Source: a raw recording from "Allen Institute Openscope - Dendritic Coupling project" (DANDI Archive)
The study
The authors image apical dendrites and cell bodies of pyramidal neurons together in visual cortex of awake mice, to ask whether dendrite-soma coupling depends on how well visual input matches predictions. Mice were habituated to Gabor-patch sequences and natural movies, whose patterns were violated in later sessions.

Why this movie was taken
It is one excerpt of many sessions, not chosen for what it shows; here the natural movies play in their habitual forward direction. Head-fixed female mouse 655580 (Rbp4-Cre;Camk2a-tTA;Ai93, 108 days), primary visual cortex, GCaMP6f in layer 5 pyramidal neurons (brighter when calcium rises). Two-photon planes recorded simultaneously: left, nominal 19 µm, aimed at apical dendrites; right, nominal 345 µm, aimed at cell bodies. A bright cell can ghost at the same spot in the other panel. Movies: 'flower' 0.7-9.7 and 10.7-19.7 s, 'Touch of Evil' 20.7-29.7 s, 'worms' 30.7-39.8 s, 'Touch of Evil' 40.8-49.8 s, with 1 s blanks between. Recorded running speed is 0 throughout. 160 frames over 50.12 s, about 0.3 s apart, each averaging three raw frames (9.5 Hz), so fast events are blurred. Motion-corrected and denoised by the authors; fixed contrast set separately per panel, gamma 0.7; panels shrunk. Scale not recorded; the picture may be rotated or mirrored.

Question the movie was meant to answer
What calcium activity, if any, appears in each plane during the familiar movies and blanks, where and when, and is it related between planes?

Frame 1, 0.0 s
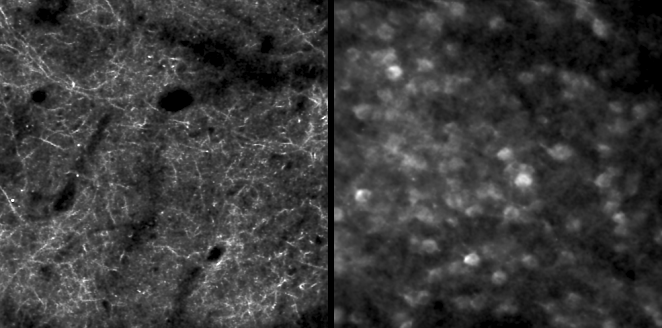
Layer 5 pyramidal neurons are the main output cells of visual cortex. Each sends an apical dendrite up to a tuft near the brain surface, where long-range feedback arrives, while basal dendrites and the soma integrate more local and feedforward input. In other work, somatic spikes propagating back into the tuft, or tuft inputs driving dendritic calcium spikes, can couple the two compartments. GCaMP6f reports the resulting calcium rises, so the recording probes whether tuft and soma act together while a motionless, awake mouse watches familiar movies.

The cells are now in the grey interval before the first movie. In the superficial plane, a dense mesh of thin, beaded processes fits intermingled tuft branches from many neurons, interrupted by unlabelled round and elongated gaps that are probably blood vessels. In the deep plane, somata sit in diffuse neuropil; several show a rim around a darker centre, as expected of GCaMP largely excluded from the nucleus. A handful of somata are much brighter than their neighbours, and a few dendritic spots stand out. One frame cannot tell recent spiking from high expression or resting calcium, and no branch can be traced to its soma across the unimaged depth between planes.

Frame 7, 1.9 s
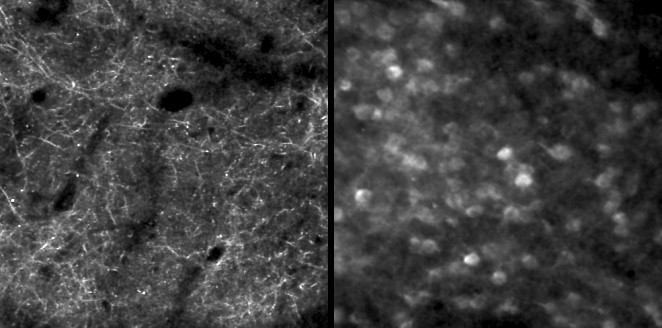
Two layer 5 neurons fire, probably in brief bursts, before the flower movie begins, so movie onset cannot have triggered them. Their somata, one in the central cluster and one below it, flare together by 0.3 s. The lower soma, already somewhat raised in the first frame, is fading at 0.6 s and is back near that level by about 1.3 s. The central soma stays bright through 0.6 s, then declines but keeps about a third of its rise at 1.9 s, perhaps from more spikes or slower calcium clearance. The rapid rise and the loss of most signal within about a second fit GCaMP6f and show that brightness in these two cells partly reflects activity. Shared timing alone does not show they are connected.

After movie onset, two small somata near one side brighten from 1.6 s, and by 1.9 s several more cells, including a left-central group and two near the bottom edge, are starting to rise together, roughly a second into the movie. Shared visual drive or spontaneous co-activity could do this. The tuft mesh shows no matching widespread flare, only a short segment brighter than at the start. Spikes may not have invaded the tufts strongly, or these cells' tufts may lie outside the plane.

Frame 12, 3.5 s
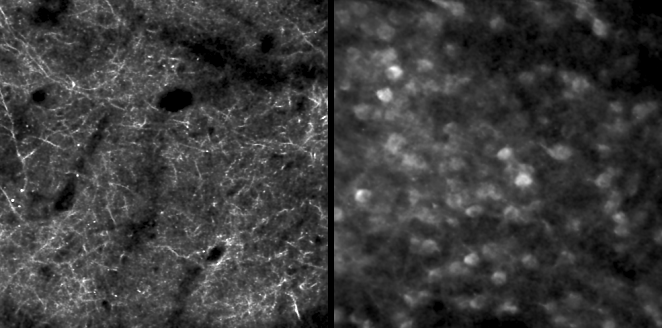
Tuft branches now join in: about two seconds into the flower movie, just after the broadest somatic co-activation so far, scattered stretches of apical dendrite show calcium rises lasting well under a second. At 2.2 s roughly a fifth of the somata that flare at any time in this excerpt are raised together. At 2.5 s, short tuft segments flare near the upper vessel, beside the elongated vessel gap and toward the lower edge, and a pair of short branches rises near the side edge, peaking at 2.8 s; most have faded by 3.2 s. A separate segment near the lower corner appears by 2.8 s and is still bright at 3.5 s, when a long branch at the opposite side also brightens. These could be invading somatic spikes or locally driven dendritic events.

In the deep plane, a soma beside the lower bright cell rises by 2.2–2.5 s. Two near the bottom edge climb from about 2.2 s and peak at 2.5–2.8 s, in step with the side-edge tuft branches, which makes them candidate partners. Another soma in the upper cluster brightens by 3.5 s. One peripheral soma and its attached process brighten together by 2.5–2.8 s, suggesting spread between neighbouring compartments of that cell. At 0.3 s sampling, overlapping timing neither proves pairing nor shows which led.

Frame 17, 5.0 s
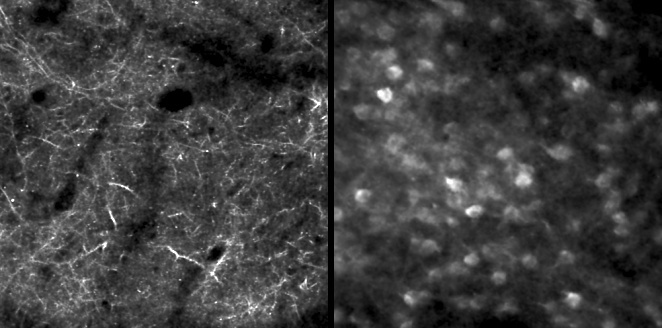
Tufts and somata become active together at 5.0 s, with the strongest tuft activity so far, after about a second in which the tufts mostly quieten: the side-edge and lower-corner branches fade by about 4.4 s. Within one sample, several separate tuft segments then light up, including a branch leading to the lower vessel gap and another just beyond it. They may be sister branches of one or a few neurons crossing the thin plane. In other work, nearly all tuft calcium events in V1 layer 5 cells were shared among a cell's branches (PMC6974354), so a widespread event is more likely than many isolated local inputs.

In that same sample, a soma just below the steadily bright upper-cluster cell, dimmed by 3.8 s, fires again, and a central soma and one near the bottom edge flare. Two others had started earlier, at about 4.4 s, so the somata are not all synchronised. Spikes invading the tuft, tuft-driven bursts or shared input could all produce this overlap. If a movie feature drove it, similar activity may recur near 15 s, in the second flower showing.

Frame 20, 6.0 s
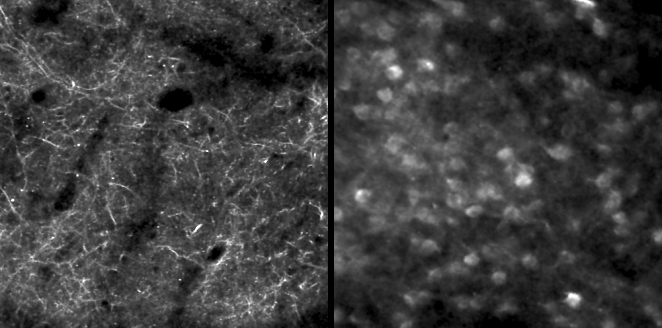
The tuft event now looks like one shared dendritic event. Several separated branches, including the one leading to the lower vessel gap, were rising at 5.0 s, peak together at 5.4 s, keep about two-thirds of their signal at 5.7 s and are nearly back to their starting level at 6.0 s. That common time course strengthens the sister-branch idea, though co-driven neurons could do the same. The segment beyond the gap peaks at 5.0 s and is already fading, so it may be a different dendrite.

Two somata are candidate partners. The central soma also peaks at 5.4 s, but it is nearly full at 5.0 s and falls to about 40% by 5.7 s, ahead of the tufts. It shares its panel position with one flaring branch; ghosting is unlikely to explain it, because the other equally bright branches leave almost no trace in the deep plane and its signal has the outline of a cell body. A bottom-edge soma peaks at 5.4 s too and outlasts the tufts, still above half at 6.0 s. Neither matches them exactly. The upper-cluster soma is already falling at 5.4 s. At 6.0 s a structure at the top edge flares, and a short tuft segment active since 5.7 s persists, so activity has probably passed to other cells.

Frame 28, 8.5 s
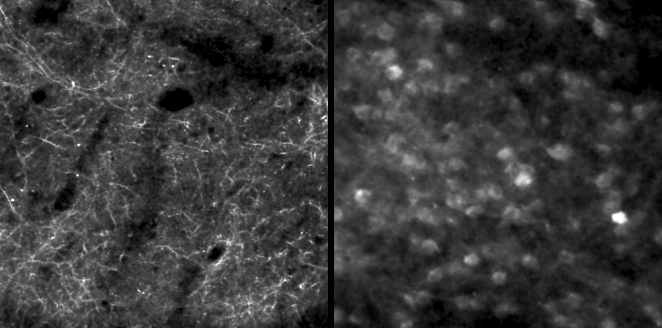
Many layer 5 somata brighten together at 6.3 s, the broadest somatic co-activation of the flower showing, and then single cells fire in turn while the tufts stay comparatively quiet. About a fifth of the somata that flare in this excerpt are raised at 6.3 s. A soma just below the central cluster peaks then and is almost back to its starting level by 6.9 s. One in the left-central group, brightest at 6.3–6.6 s, declines gradually until about 8.2 s, perhaps because it fired a longer burst. Two somata near opposite sides of the field begin at 6.3 s, peak at 6.6–6.9 s and largely fade by 7.6 s, and a small one near one side brightens and fades with them. Another near the side edge is very bright at 8.2 s and still is at 8.5 s.

The tuft segments lit at 6.0 s fade by 6.3 s, and only short segments follow, one beside the upper vessel at 6.3–6.6 s and one below it around 7.3–7.6 s. Strong, shared somatic calcium therefore occurs without a broad tuft event in this plane, though these cells' tufts may lie elsewhere. The later, successive cells may prefer different movie moments; repeats in the second flower showing would support that over spontaneous firing.

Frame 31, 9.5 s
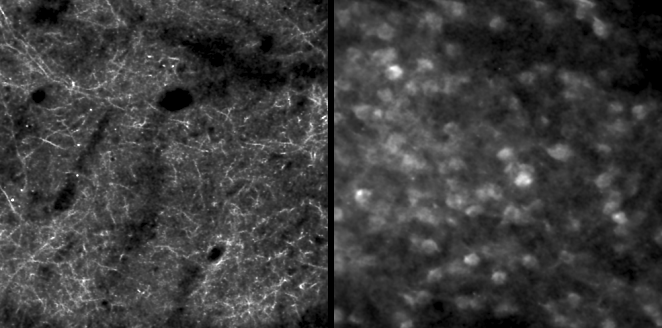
Layer 5 activity is winding down as the flower movie nears its end. The soma by the side edge, very bright at 8.5 s, loses most of its signal by 8.8 s and fades more slowly until 9.5 s. It has probably stopped its burst, leaving calcium clearance and GCaMP6f decay to set the fall. Another soma higher along the same edge starts to brighten at 8.8 s, is clearest at 9.1 s and is weaker by 9.5 s, a smaller event consistent with fewer spikes. A small soma near the opposite edge rises only at 9.5 s, still before the movie ends.

The tufts show no broad event even as the brightest soma decays. Only a pinpoint spot near the elongated vessel gap appears by 9.1 s and persists, perhaps a dendrite crossing the plane or a local calcium rise. No soma flares at the matching deep position, so ghosting is an unlikely explanation. Similar somatic events near 19 s would favour movie-locked responses.

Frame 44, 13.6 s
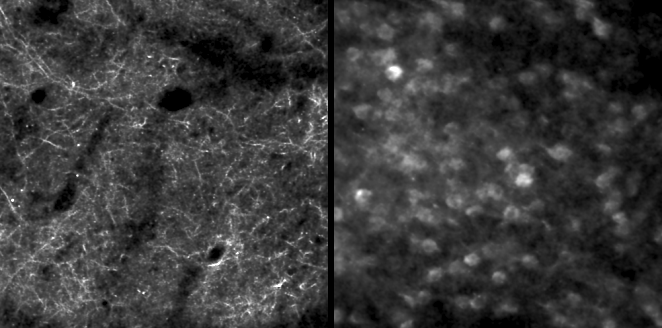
Layer 5 neurons fire through the blank, then somata and tuft branches become active together soon after the second flower showing starts. A soma in the upper middle of the deep plane flares from 10.1 s, during grey, so it needs no movie drive. Small somata follow at 10.4 s and, right at movie onset, 10.7 s. At 11.0 s a pair of tuft branches beside the elongated vessel gap lights up, in the same sample as a low soma and one below the upper cluster, whose neighbour peaks at 11.3 s. The branches are nearly gone by 11.7 s; the low soma keeps about a quarter of its signal and the upper one about two-thirds. No soma flares at the branches' matching deep position, arguing against ghosting, but these cells could be partners or share drive.

At 12.6 s the steadily bright upper-cluster soma surges, so its usual glow does not mean it is silent. The same short side-edge branches that flared at 2.5–2.8 s light up again, and the same two bottom-edge somata peak at 12.9 s. All come about two seconds after flower onset, within about one sample of the first showing: a candidate movie-locked response, and a recurrent tuft–soma pairing. At 13.6 s branches beside the lower vessel and toward the lower corner flare; the corner one is not the branch active at 2.8–3.5 s.

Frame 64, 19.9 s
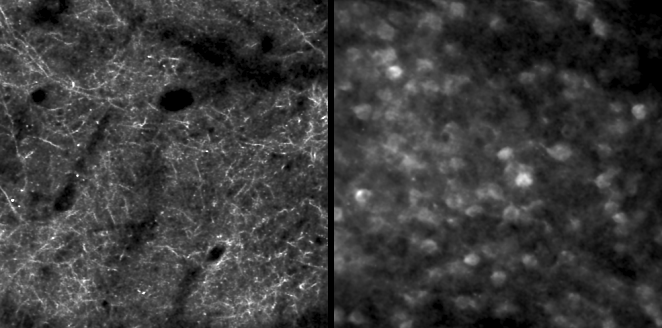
Layer 5 activity stays sparse through the rest of the second flower showing, but two cells repeat their timing from the first. The upper-cluster soma keeps dimming as its burst clears, while the lower-corner and lower-vessel tuft branches have quietened by 14.5 s. At 14.2–14.5 s a soma in the left-central group flares, fading by 15.8 s. A small soma near the same side peaks at 16.7 s, six seconds into the movie, and is nearly gone by 17.6 s; the same cell brightened at 6.3–6.6 s, at almost the same point of the first showing. No broad tuft event accompanies either.

At 18.9 s a branch near the upper corner lights up, with no soma at its matching deep position, so ghosting is unlikely. The side-edge soma begins to rise then, flares at 19.2 s and has lost most of its signal by 19.9 s. It is the cell that peaked at 9.1 s, so both peaks come about 8.4–8.5 s after flower onset; the second is nearly three times larger. That makes it a candidate movie-locked response with variable strength. The multi-branch tuft event of 5.4 s does not recur near 15 s, so repetition is limited to particular cells.

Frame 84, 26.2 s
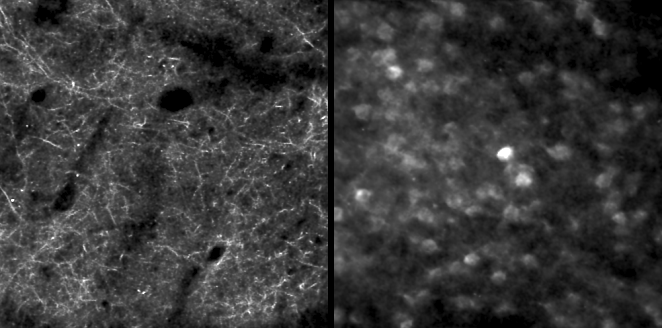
A thick, branching stretch of tuft and a soma in the middle of the deep plane become active together at 24.3–24.6 s, after single layer 5 somata fire around the start of the first "Touch of Evil" showing. A soma in the lower corner rises at 20.2 s and peaks at 20.5 s, in grey. The upper soma of the central cluster flares at 21.1 s, about 0.4 s after movie onset, and fades slowly until about 23.3 s; it fires again at 25.8–26.2 s. The soma just above the steadily bright upper-cluster cell rises at 23.6 s, peaks at 24.0 s and is nearly down by 25.2 s.

At 24.3 s the branches converging on the upper corner light up, with many short segments elsewhere in the tuft plane; most signal is gone by 24.9 s. The middle soma rises in the same two samples and falls by the same fraction, about four-fifths by 24.9 s, with no tuft flare at its matching position to suggest ghosting. It is therefore a good partner candidate, though one event could be shared drive, and two other somata, at the bottom edge and lower side, also flare. The strong central-cluster flares have no broad tuft partner. Earlier, a short segment near the lower side edge brightens at 22.1 s and fades by 23.0 s.

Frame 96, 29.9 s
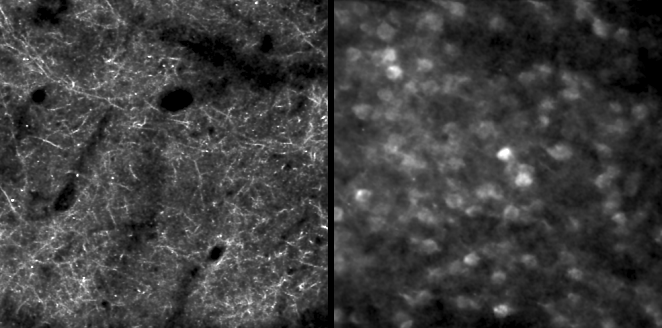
One layer 5 neuron fires repeatedly while its neighbours stay comparatively quiet, then several somata brighten together around the end of the movie. The upper soma of the central cluster loses its 26.2 s signal by 28.1 s, flares even more strongly at 28.7 s, and fades again through 29.9 s. This second rise points to a fresh burst rather than slow clearance. Its lower neighbour stays nearly steady, so the drive is not shared across the cluster, and the tufts show no broad event at 28.7 s.

Near the bottom edge and toward the upper right of the deep plane, somata begin to rise at 29.6 s, at the very end of the movie. At 29.9 s, about 0.2 s after the screen turned grey, the upper-cluster soma that fired at 24.0 s and several fainter ones are brightening too, with a few short tuft segments. Because some cells start before grey, this could be a late-movie response or spontaneous co-activity; an offset response could explain only the later ones. Repeats near 48.8 and 50.0 s would favour movie locking.

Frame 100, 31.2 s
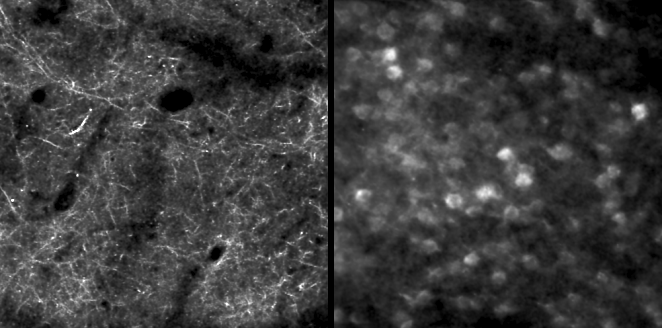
Layer 5 cells stay active through the grey blank, and a long tuft branch joins in before the "worms" movie starts at 30.7 s. The upper-cluster soma flares strongly at 30.3 s, stays bright at 30.6 s and then fades, and the upper soma of the central cluster fires a third time at 30.3 s. At 30.6 s, a branch running toward the upper vessel lights up along its length, with shorter pieces beside the vessel, and is nearly back to its starting level by 31.2 s. No soma flares at the branch's matching deep position, so ghosting is unlikely. A soma toward the side edge jumps in the same sample and declines with a slightly slower course, so it matches the branch in time better than the upper-cluster soma, which led by about one sample. Either could be the partner, or neither.

A different short branch rises faintly at 30.9 s and strongly by 31.2 s, when another side-edge soma flares abruptly and two lower-central somata brighten. About 0.5 s after onset, these somata could be responding to the movie, but spontaneous firing remains possible without a repeat of "worms".

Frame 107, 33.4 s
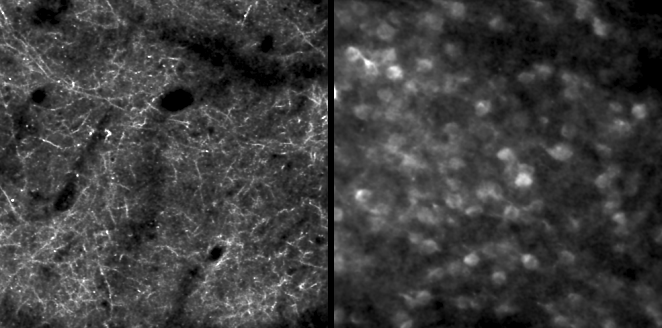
Layer 5 activity passes to new neurons as the "worms" movie runs, and the tufts add brief local events. The side-edge soma and two lower-central somata decline by 31.8 s, so their bursts have probably ended. A soma at the opposite edge rises at 31.5 s, peaks at 31.8 s and is largely gone by 32.8 s, while one in the upper middle brightens by 32.8 s and stays up.

The short tuft branch fades quickly after 31.2 s. Branches near the lower edge flare from 32.5 to 32.8 s and are gone by 33.1 s. A bottom-edge soma brightens with them from 32.5 s; it lies close to one branch's matching position, but other branches this bright leave almost no trace in the deep plane, so ghosting is unlikely and it is a possible partner.

By 33.4 s, a process beside the upper cluster, faint at 33.1 s, lights up strongly. It runs beside a soma that had been brightening since 32.5 s and also peaks now, perhaps calcium in that cell's dendrite. A soma at the edge of the field is bright too. A hooked tuft segment by the elongated vessel gap flares as well, without a matching deep soma, so their overlap need not be coupling.

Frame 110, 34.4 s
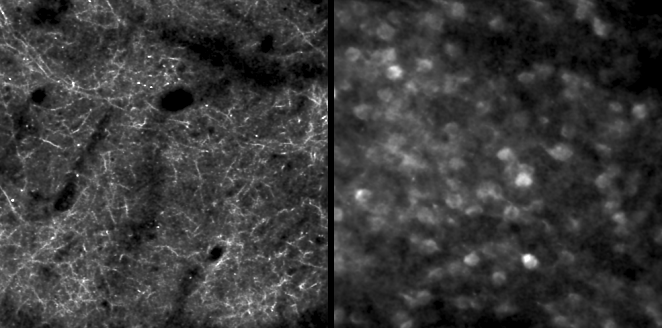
A layer 5 neuron in the lower part of the deep plane fires what is probably a strong burst about three seconds into "worms", together with a multi-branch tuft event. Its soma jumps from a dim rim to a fully bright body at 33.7 s, and a process leaving it brightens too, consistent with calcium entering a dendrite. In the same sample, separated tuft segments light up beside and below the elongated vessel gap and along a branch toward the lower edge. No tuft structure flares at the soma's matching position, so ghosting is unlikely.

The tuft segments keep about 40–80% of their peak at 34.0 s and about a fifth at 34.4 s, while the soma is almost undiminished at 34.0 s and still at half at 34.4 s. Somatic calcium signals are known to rise and decay more slowly than dendritic ones in these cells (PMC6974354), so this lag fits one cell; longer somatic firing would also explain it. This is a good coupling candidate, but shared input to different cells remains possible.

The hooked segment is largely gone by 33.7 s and the upper-cluster process by 34.0 s, as the upper-middle soma also dims.

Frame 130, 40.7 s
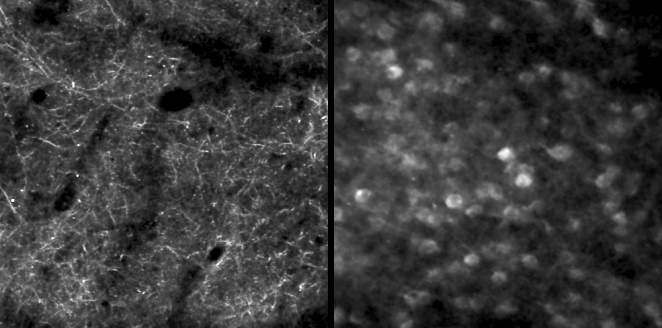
The lower layer 5 neuron's burst ends, and activity passes to a soma in the lower corner and then to the upper soma of the central cluster as "worms" finishes. The lower soma loses most of its signal by 35.3 s, then shows a smaller second rise at 36.6–36.9 s, so it fires again rather than only clearing calcium. The corner soma is very bright from 35.6 s, fades, and flares again at 38.1 s. The upper soma of the central cluster rises slightly at 37.8 s, then surges within two samples to its peak at 38.8 s. It still holds over half of that at 40.0 s, a slow fall that suggests continued spiking. The same cell fired during "Touch of Evil", so it is not selective for that movie; it may respond to shared features or fire spontaneously.

Around movie offset, at 39.7–40.3 s, short tuft segments near the lower side edge and in mid-field brighten with several modest somata. By 40.3–40.7 s, during grey, a soma below the cluster flares around a darker nucleus, too early for the next movie to have started it.

No broad tuft event accompanies either strong somatic flare, though those cells' tufts may lie outside the plane.

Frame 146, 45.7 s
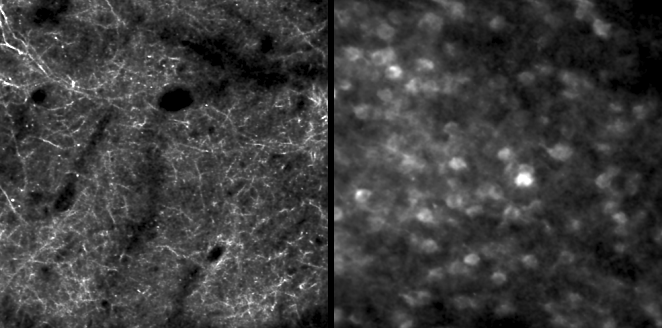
A multi-branch apical tuft event and several layer 5 somata become active together at 45.7 s. The thick branches converging near the upper corner of the tuft plane, near their starting level at 44.8 s, are now very bright. They are the same branches that flared at 24.3–24.6 s, and the same middle soma brightens with them again. The lower soma of the central cluster and one toward the left also flare, but neither joined the earlier event, so the middle soma is the best-supported partner. The repeat comes about a second later in "Touch of Evil" than the first, which argues against strict movie locking. Ghosting is unlikely: no tuft flares at the somata's positions.

Earlier, the two somata active at 40.7 s dim. A left-central soma and one near the side flare at 41.0–41.3 s, soon after movie onset. A branch at the top of the tuft plane lights up at 42.6–42.9 s. At 43.2 s the upper-cluster process flares again, though the soma beside it rises only slightly, and a long tuft branch below the upper vessel brightens through 43.5 s; both are gone by 44.1 s. At 33.4 s that process flared with a different tuft segment, weakening any fixed pairing. The upper-cluster flare of 24.0 s is not visible at 44.1 s.

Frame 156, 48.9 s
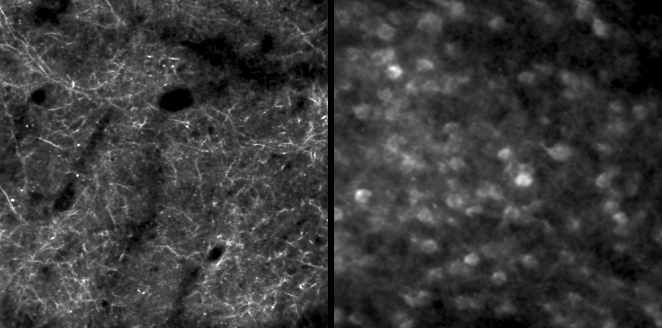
The tuft event peaks at 46.0 s together with three layer 5 somata, and then all of them decline, the tuft faster than two of the three. By 46.3 s the corner branches have fallen to about 20–45% of their peak, while the middle soma keeps about half and the lower soma of the central cluster about 70%; the left soma drops with the tufts. By 46.7 s the branches are down to about an eighth, the middle soma to a sixth and the cluster soma to a third. The small lag in the middle soma fits the slower calcium signals known from somata compared with dendrites of the same layer 5 cells (PMC6974354), so it does not argue against this pairing. The cluster soma's longer tail may reflect more spikes in a cell whose tuft is not in view.

Activity is then sparse. At 47.9–48.2 s a few short tuft segments brighten, one toward the lower edge and others near the side, and a soma near the side edge flares briefly at 48.2 s. The upper cluster soma does not repeat its 26.2 or 28.7 s flares, arguing against strict movie locking in that cell.

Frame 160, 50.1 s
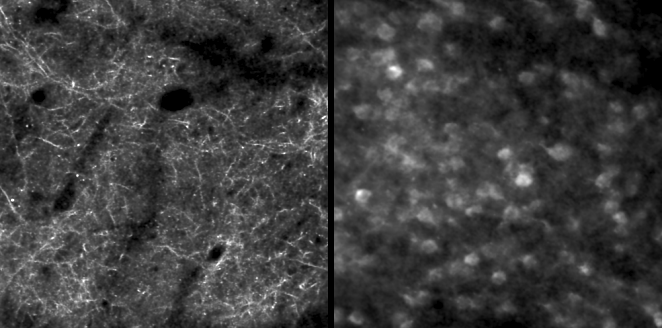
Layer 5 activity ends with a few somata firing without a broad tuft event. A small soma in the lower part of the deep plane starts to brighten at 49.8 s, right at movie offset, and is clearly brighter at 50.1 s. Two somata at the lower corners also look brighter at 50.1 s. Late-movie drive, an offset response or spontaneous firing all remain possible. The lower soma of the central cluster barely changes, so its fast calcium decay is over, and the tuft plane is quiet apart from pinpoint spots.

The upper-cluster soma that flared at 29.9 s shows no clear repeat, weakening movie locking or a reliable offset response in that cell.

Across the excerpt, somata fired sparsely, sometimes in loose groups and otherwise in turn, in movies and blanks alike. Broad tuft events were rarer and briefer; those near 5, 24.5, 33.7 and 45.7 s overlapped with somatic flares, while many somatic flares had no visible tuft partner. One set of branches and one soma flared together both times that either was strongly active, as expected of a single coupled neuron, though untraced branches cannot prove pairing.

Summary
Layer 5 pyramidal neurons integrate input at the soma and in an apical tuft near the brain surface; spikes travelling up or dendritic calcium events can link the two. Here, somata fired sparsely, in movies and blanks alike: in loose groups at 2.2, 6.3 and 29.9 s, otherwise mostly in turn. Two flared at 0.3 s, before any movie. The upper soma of the central cluster flared repeatedly, at 0.3, 21.1, 25.8–26.2, 28.7 and 38.8 s.

Tuft activity was mainly short segments lasting under a second. Broader, multi-branch events came at 5.0–5.4, 24.3–24.6, 33.7 and 45.7–46.0 s, each overlapping somatic flares. The events at 24.5 and 46 s used the same branches and came with the same middle soma. Most cells returned near their starting level, so these were transient responses on stable baselines. Some somata were persistently bright, probably from expression or resting calcium, yet one of these still flared strongly at 12.6 s.

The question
Largely answered for where and when; only partly for cause. Both planes show calcium activity in movies and blanks: individual somata flare in grey at 0.3, 10.1, 20.2 and 30.3 s, and a tuft branch does at 30.6 s. Movie locking is possible for a few cells and not general. In both flower showings, two bottom-edge somata and a pair of side-edge tuft branches peak about 2 s after onset, and a side-edge soma peaks at about 8.4 s, each within about one sample. The 5.4 s tuft event did not repeat, the "Touch of Evil" somatic flares did not recur at matching times, and population activity in the two flower showings was hardly more alike than in the best-matching pair of different movies. Two showings cannot settle it.

The planes are related for some cells. The upper-corner branches and the middle soma were strongly active only twice, together both times (correlation 0.90; at most 0.36 when one trace is shifted in time). Many strong somatic flares, as at 26.2 and 28.7 s, lack a broad tuft partner, but their tufts may lie outside the plane. Ghosting explains little, because bright cells and branches leave almost no trace in the other panel. Branches are untraced and 0.3 s sampling hides order, so coupling in a single cell is likely for that pair but unproven.

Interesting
First, the upper-corner branches and the middle soma flared together at 24.3–24.6 and 45.7–46.0 s, while the other somata active at those moments differed. This is the best evidence here for one neuron seen in both planes, and fits the high tuft–soma coupling reported in V1 layer 5 (PMC6974354). The recurrence is sure, the identity is not; tracing the cell through a volume stack would test it.

Second, the side-edge branches and bottom-edge somata repeated about 2 s into both flower showings. A flower feature may drive them together, or it may be chance among many cells. Confidence is moderate to low; many more repeats with shuffled timing would decide, and would also show whether the tuft–soma pairing holds when the movie does not drive it.

Third, tuft calcium fell before somatic calcium at 33.7–34.4 s and for two somata at 46.0–46.3 s, but the middle soma and its branches fell together at 24.6–24.9 s, and the central soma fell before the tufts at 5.4–5.7 s. Somatic signals are known to be slower than dendritic ones in these cells (PMC6974354), so a somatic lag fits one cell, a longer burst could add to it, and the early-falling central soma is probably not the partner of the 5.4 s tufts. Faster imaging of a traced cell would test this.

